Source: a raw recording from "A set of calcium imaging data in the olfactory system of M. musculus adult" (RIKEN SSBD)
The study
In vivo two-photon GCaMP imaging of the adult mouse olfactory system, from sensory neurons to mitral/tufted cells, comparing activity during nasal airflow and during odors at several dilutions.

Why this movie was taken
It is a blank (no-odor) trial, inferred from the file name, in a concentration series with mixtures containing acetophenone or guaiacol. The mouse is living and tracheotomized, with artificial sniffing at one cycle per 0.6 s (inferred). The view is the olfactory bulb; GCaMP3 reports calcium in mitral/tufted cells (dendrites in glomeruli, inferred). Both panels show the same 509 x 24 µm strip, 0.66 µm per pixel, enlarged 3x. Top: gray fluorescence, fixed contrast, gamma 0.8, lightly smoothed. Bottom: dF/F against the mean of 48-53 s, 4 µm blur: black no change, red +30%, yellow +80%, white +150% or more, blue -25%, cyan -50%. There are 207 frames, 0.106 s apart, each the mean of 3 scans, covering 48.0 to 69.8 s of a 73 s recording. No stimulus or breathing trace exists; odor onset in the other trials is inferred at about 55 s. Motion, bleaching and detector offset are uncorrected, so drift can look like signal. The recording was not chosen for its content and may be uneventful.

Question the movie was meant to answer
Without odor, does fluorescence in the strip change over time or with the sniff cycle, and if so when and where?

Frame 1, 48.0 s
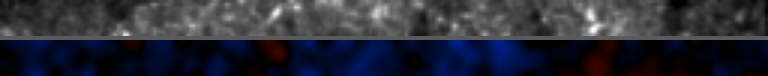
Mitral and tufted cells, the output neurons of the olfactory bulb, are at rest with no odor, while artificial sniffing pulls clean air through the nose about every 0.6 s. Each cell normally sends an apical dendrite into one glomerulus, where sensory axons sharing a receptor type release glutamate onto it, and local interneurons restrain and time its output. In other work, sensory neurons respond to airflow itself as well as to odor, so a blank sniff can still drive or inhibit particular glomeruli. GCaMP3 reports the resulting calcium, but slowly enough to blunt fast sniff-locked changes.

Here the strip shows a dense mottled neuropil, probably interwoven dendritic tufts, with a few brighter spots that may be thicker dendrites cut by the optical plane, and darker gaps that may be vessels or unlabelled tissue between glomeruli. Calcium signal lies close to baseline: much of the neuropil is slightly below its 48–53 s mean, and a few small patches are slightly above it. Such a pattern could be a low phase of the sniff cycle, ongoing activity, photon noise or slight tissue movement, and one frame cannot separate these. Repetition at the sniff interval in the same patches would favor airflow-driven activity.

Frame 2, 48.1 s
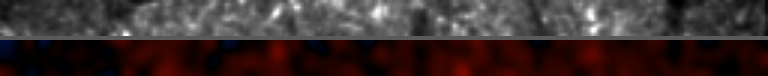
Calcium signal in the mitral/tufted neuropil moves from slightly below its 48–53 s mean to slightly above it within about 0.1 s, across most of the strip. One end, beyond a dark gap, only returns to about its mean. Mouse glomeruli have a median effective diameter of about 78 µm [PMC12686850], so a strip of about 500 µm probably crosses several, and the rise, only about 2–6%, is not confined to one glomerulus-sized patch.

Such a shared rise could come from a sniff: airflow would excite sensory axons in many glomeruli almost together, and their glutamate would depolarize the dendritic tufts and let calcium in. GCaMP3 can begin to brighten this quickly. The dendrite-like spots keep their places and their contrast against the surrounding neuropil, so the same structures have brightened rather than a different depth coming into view, although one pair of frames cannot exclude a small shift. Airflow remains a guess until the rise repeats every 0.6 s or so.

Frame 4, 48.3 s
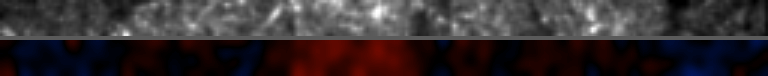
One glomerulus-sized territory now follows a different time course from its neighbours. Between a narrow dark gap and a broader one, a patch of neuropil about 80 µm wide was only near baseline when the shared rise began. It climbed to roughly 10% above its mean about 0.1 s later and stays raised, while much of the flanking tissue falls back and both ends dip below baseline. The patch fits a single glomerulus in size and borders, so its mitral/tufted dendrites are probably getting a later or stronger input from one receptor type's axons, possibly driven by airflow.

The flanks fall by only about 5% within 0.1 s. GCaMP3 signals decayed in roughly 0.2 s in beating heart cells [PMC4630588], and the 48–53 s mean averages over sniffs rather than marking resting calcium, so clearance and unbinding can account for a fall of this size. Uneven tissue movement could still affect the patch, so its repetition at the sniff interval is the test.

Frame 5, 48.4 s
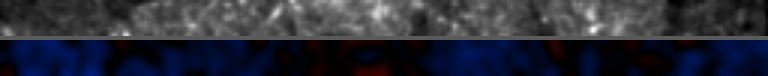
The putative glomerulus now loses its raised signal, last among its neighbours: its neuropil drops from roughly 8% above the mean to near baseline, with only faint remnants, while most of the strip is already slightly below its mean. Its fall is thus as late as its rise, so its mitral/tufted dendrites seem to run through the same calcium change as the flanks, slightly delayed.

The change spans a whole glomerulus-sized territory, too coherent for photon noise alone, and stops at its borders. A drop of 8% in 0.1 s is not too quick for GCaMP3 if calcium is falling toward a resting level well below the 48–53 s mean. The dendrite-like spots keep their arrangement and contrast as the tissue dims, which argues against a shift of the tissue in depth. A later sensory input, or local inhibition that delays these dendrites, is the better reading, but a single cycle cannot settle it. Return of the rise in the same patch about 0.6 s later, again behind the flanks, would support airflow.

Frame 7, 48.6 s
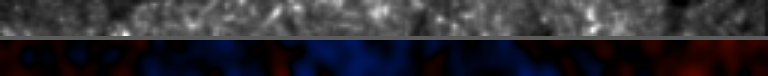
The strip reaches a low point and then begins to recover in a set order. The neuropil first dims across nearly the whole strip, including the putative glomerulus, which falls about 6% below its mean. Within the next 0.1 s the far end beyond the broad dark gap, where the earlier shared rise was weakest among the brightening territories and faded first, brightens evenly to about 4% above its mean. The opposite end and the flanks return to near baseline, while the putative glomerulus is still about 5% low.

This looks like the start of a second cycle: about one sniff interval after 48.0 s, mitral/tufted dendrites at the far end take up calcium first and the putative glomerulus lags, as it did in the first cycle. Sensory axons reaching different glomeruli at different sniff phases would give such opposite signs, as would unequal inhibition. The changes are only a few percent, so movement or noise could still contribute. A shared rise near 48.7 s, followed by the patch's rise about 0.1 s later, would be the stronger test.

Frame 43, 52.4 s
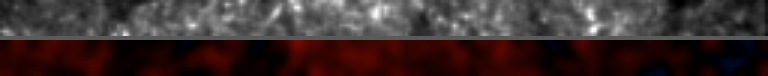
The bulb tissue shows a steady rhythm at the sniff interval, about 0.60 s per cycle, with no odor and no lasting strip-wide change in level. Over one cycle the mitral/tufted neuropil falls from roughly 7% above its mean to about 10% below within 0.3 s where the swing is strongest, then recovers, while the dendrite-like spots and dark gaps keep their arrangement. The opposite end also drifts by a few percent over several seconds.

The timing differs by territory. The far end beyond the broad dark gap recovers first and has already dropped back at 52.4 s. The flanks follow, and the putative glomerulus comes last, about 0.06 s behind the flanks and 0.15 s behind the far end, a lag that recurs in each cycle.

Such a repeated order fits sensory axons driving glomeruli at slightly different sniff phases; in other work, mitral and tufted cells lock to the sniff without odor [PMC7378796]. High and low phases show the same structures at different brightness, with lateral shifts far below a micrometre, so movement probably adds little. Breathing through the tracheotomy need not share this rhythm.

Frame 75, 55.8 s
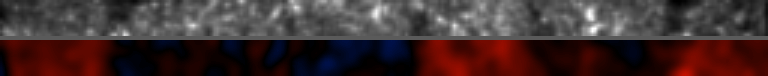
An abrupt, territory-specific event now breaks the steady rhythm, starting within one sniff at about 55.1–55.2 s. The far end beyond the broad dark gap and its neighbour brighten first, to about 19% and 17% above their means by 55.2–55.3 s, well beyond any earlier swing. The territory across the putative glomerulus's broader border follows, reaching about 20% at 55.4 s, and the opposite end rises to about 13%. The putative glomerulus and its neighbour across the narrow border do the reverse: both fall about 8–10% below their means, and only the putative glomerulus recovers fully, to about 10% above at 55.5 s. By 55.8 s a second rise begins in the territory across the broader border and at both ends.

Excitation of some glomeruli with a dip in others, sharp at their borders, fits a stimulus reaching the nose, with interneurons probably restraining the rest. Odor trials from this animal respond at about the same moment, 54.8–55.3 s, so switching of the odor line is the likely trigger. Residual odor or a change in flow could both do this in a presumed blank, and nothing here separates them. The same structures simply brighten or dim, so drifting focus is a poor explanation.

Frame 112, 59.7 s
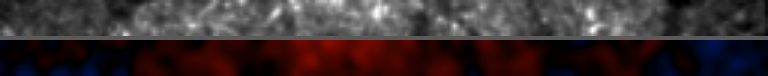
The event of 55 s changes hands: the territories that rose first lose their response, while two neighbouring glomerulus-sized territories hold raised calcium for seconds. The putative glomerulus, which had dipped, jumps to about 19% above its mean at 56.0 s, one sniff later than the others, and then swings from slightly below baseline to about 15% above. The territory across its broader border peaks at about 23% in the sniff of 55.9 s and declines slowly. The neighbour across its narrow border climbs more gradually, reaching about 14% by 58.4–59.0 s. The territory just before the broad dark gap returned to baseline within about a sniff, the far end faded over a few sniffs, and the opposite end was a few percent below its mean by 58.9 s.

The sniff rhythm and its order continue through this; at 59.6–59.7 s the putative glomerulus is still raised as the far end falls below its mean. Separate time courses in adjoining territories suggest sustained drive to some glomeruli, with adaptation or inhibition ending it in others. Residual odor or altered airflow could supply the drive. Bleaching cannot raise one territory while lowering another.

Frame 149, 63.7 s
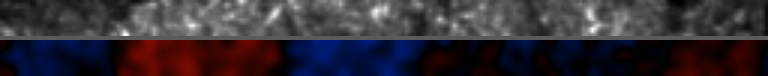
The raised calcium ends in two glomerulus-sized territories together, while their neighbour keeps its own. Over about 61.2–62.3 s the putative glomerulus and the territory across its broader border drop from a few percent above their means, averaged over a sniff, to about 6–7% below. The neighbour across the narrow border stays about 4% above. The rhythm runs on in all three: the putative glomerulus swings from roughly 15% below its mean to barely above it, and the neighbour from about baseline to 10–13% above.

In odor trials from this animal that keep the putative glomerulus raised, it falls steeply at about 61 s. The paired drop here therefore probably marks the end of whatever drive began near 55 s, and the later low level an after-suppression by inhibition or reduced sensory drive. The far end gives one unusually large peak at 61.2–61.3 s, perhaps a brief response to the switch back. Neither bleaching nor focus drift readily explains paired steps with sharp borders.

The sniff order survives: the far end is raised first at 63.0 s, the neighbour and other flank by 63.1 s, and the putative glomerulus is highest last, at 63.2 s.

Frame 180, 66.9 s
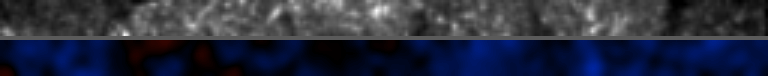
The calcium contrast between the neighbouring glomerulus-sized territories has narrowed, while the sniff-interval rhythm continues without odor. The putative glomerulus still falls to about 13% below its mean but now recovers to 3–4% above. The neighbour across its narrow border has lost much of its raised level: its peaks have declined from about 13% to 8%, and its troughs now reach about 5% below the mean. Tissue at the opposite end, and in this last cycle the territory just before the broad dark gap, stays below its mean. Bleaching or drifting focus could lower these slightly, as could weaker sensory drive.

The order holds: the far end recovers first at 66.5–66.6 s, the neighbour and other flank peak at 66.7 s, and the putative glomerulus reaches its highest at 66.8 s. Its repeated lag still favors sensory axons engaging mitral/tufted dendrites at different sniff phases. By 66.9 s nearly the whole strip has dropped, with the putative glomerulus again the last to do so. The narrowing looks like slow recovery of the suppressed territories and relaxation of the raised one toward their earlier levels.

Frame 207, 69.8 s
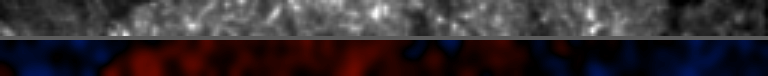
The mitral/tufted dendrites end the recording still cycling at the sniff interval, with no odor and no lasting rise in calcium. The putative glomerulus shows its lag at both turns: it stays slightly raised at 69.3 s as its flanks fall, reaches its low, about 11% below its mean, at 69.5 s, and is still low at 69.6 s as the far end and the neighbour recover to baseline. The flanks peak at 69.7 s, while it climbs to about 5% above its mean only at 69.8 s.

Its whole cycle is therefore delayed by somewhat less than one frame relative to its flanks, not merely slower to decay. Later sensory drive could do this, as could local circuits; in other work, tufted and mitral cells lock to different sniff phases without odor [PMC7378796], so the mix of dendrites could also set the phase.

The opposite end stays a few percent low, perhaps from bleaching or weaker drive. The putative glomerulus and the territory across its broader border are still slightly low when averaged over a sniff, but closer to their early levels than at 63.7 s.

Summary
Airflow reaching the nose excites sensory neurons, whose axons release glutamate onto mitral/tufted dendrites inside glomeruli; local interneurons adjust the strength and timing of the output. GCaMP3 reports the resulting calcium. Here several glomerulus-sized territories cycled at the sniff interval, 0.60 s, from 48.0 to 69.8 s. The order was fixed: the far end led, the flanks followed, and the putative glomerulus came last, about 0.06 s behind its flanks and 0.15 s behind the far end.

On this steady rhythm a second, slower event was superimposed. Within one sniff at 55.1–55.4 s, the far end, the territory before the broad gap, the territory across the putative glomerulus's broader border and the opposite end rose to about 13–20% above their means, while the putative glomerulus and its other neighbour dipped. The putative glomerulus then rose one sniff later and stayed raised with the territory across its broader border until about 61.2–62.3 s, when both dropped below their early levels. The neighbour across the narrow border stayed raised longer. The low territories partly recovered by the end.

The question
Yes, fluorescence changes without odor, in two ways. It follows the sniff cycle throughout, in every territory, with swings of about 3–10% either side of the local level. It also changes by territory from about 55.1 s to 62 s, with after-effects. No strip-wide rise persists.

The sniff rhythm is mainly calcium rather than movement. High and low phases show the same structures scaled in brightness, lateral shifts are far below a micrometre, and in odor trials from this animal the rhythm nearly vanishes in strongly suppressed territories while neighbours keep cycling. In those trials fluorescence falls 20–30% below the early mean, so the no-odor baseline itself probably contains ongoing, airflow-supported activity. What the movie cannot show is whether the drive is mechanical, or traces of odor in the carrier air; there is no breathing or flow trace, and the blank itself is inferred.

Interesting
1. The 55 s event looks like a stimulus in a trial without odor. Its onset matches the odor trials (54.8–55.3 s), and its end lies near the time, about 61 s, when the putative glomerulus drops in the odor trials that keep it raised. Residual odor or a flow change at valve switching could cause it. It is not simply a small copy of the odor responses: the territory before the broad gap is among the first to rise here but responds later with odor. I am fairly sure of the timing, unsure of the cause. Test: blanks with and without valve switching, recording flow and odor concentration.

2. The putative glomerulus is delayed in every sniff. Its sensory axons may be driven later, or inhibition or its mix of tufted and mitral dendrites may set the phase. I am confident of the lag, which is below one frame but repeats in all 36 cycles, and unsure of its source. Test: faster scanning, imaging axons and dendrites together, and changing the sniff rate.

3. Neighbouring territories take opposite levels: two dip at the onset, and after 62 s two lie low beside a raised one. Interglomerular inhibition, adaptation or suppression after excitation is possible; in other work, stronger excitation of some mitral/tufted glomeruli goes with stronger suppression of others [PMC11908152]. I am moderately sure this is physiological, since the borders are sharp and the structures unchanged. Slow bleaching could still lower the opposite end. Test: repeated blanks, and silencing inhibitory interneurons.

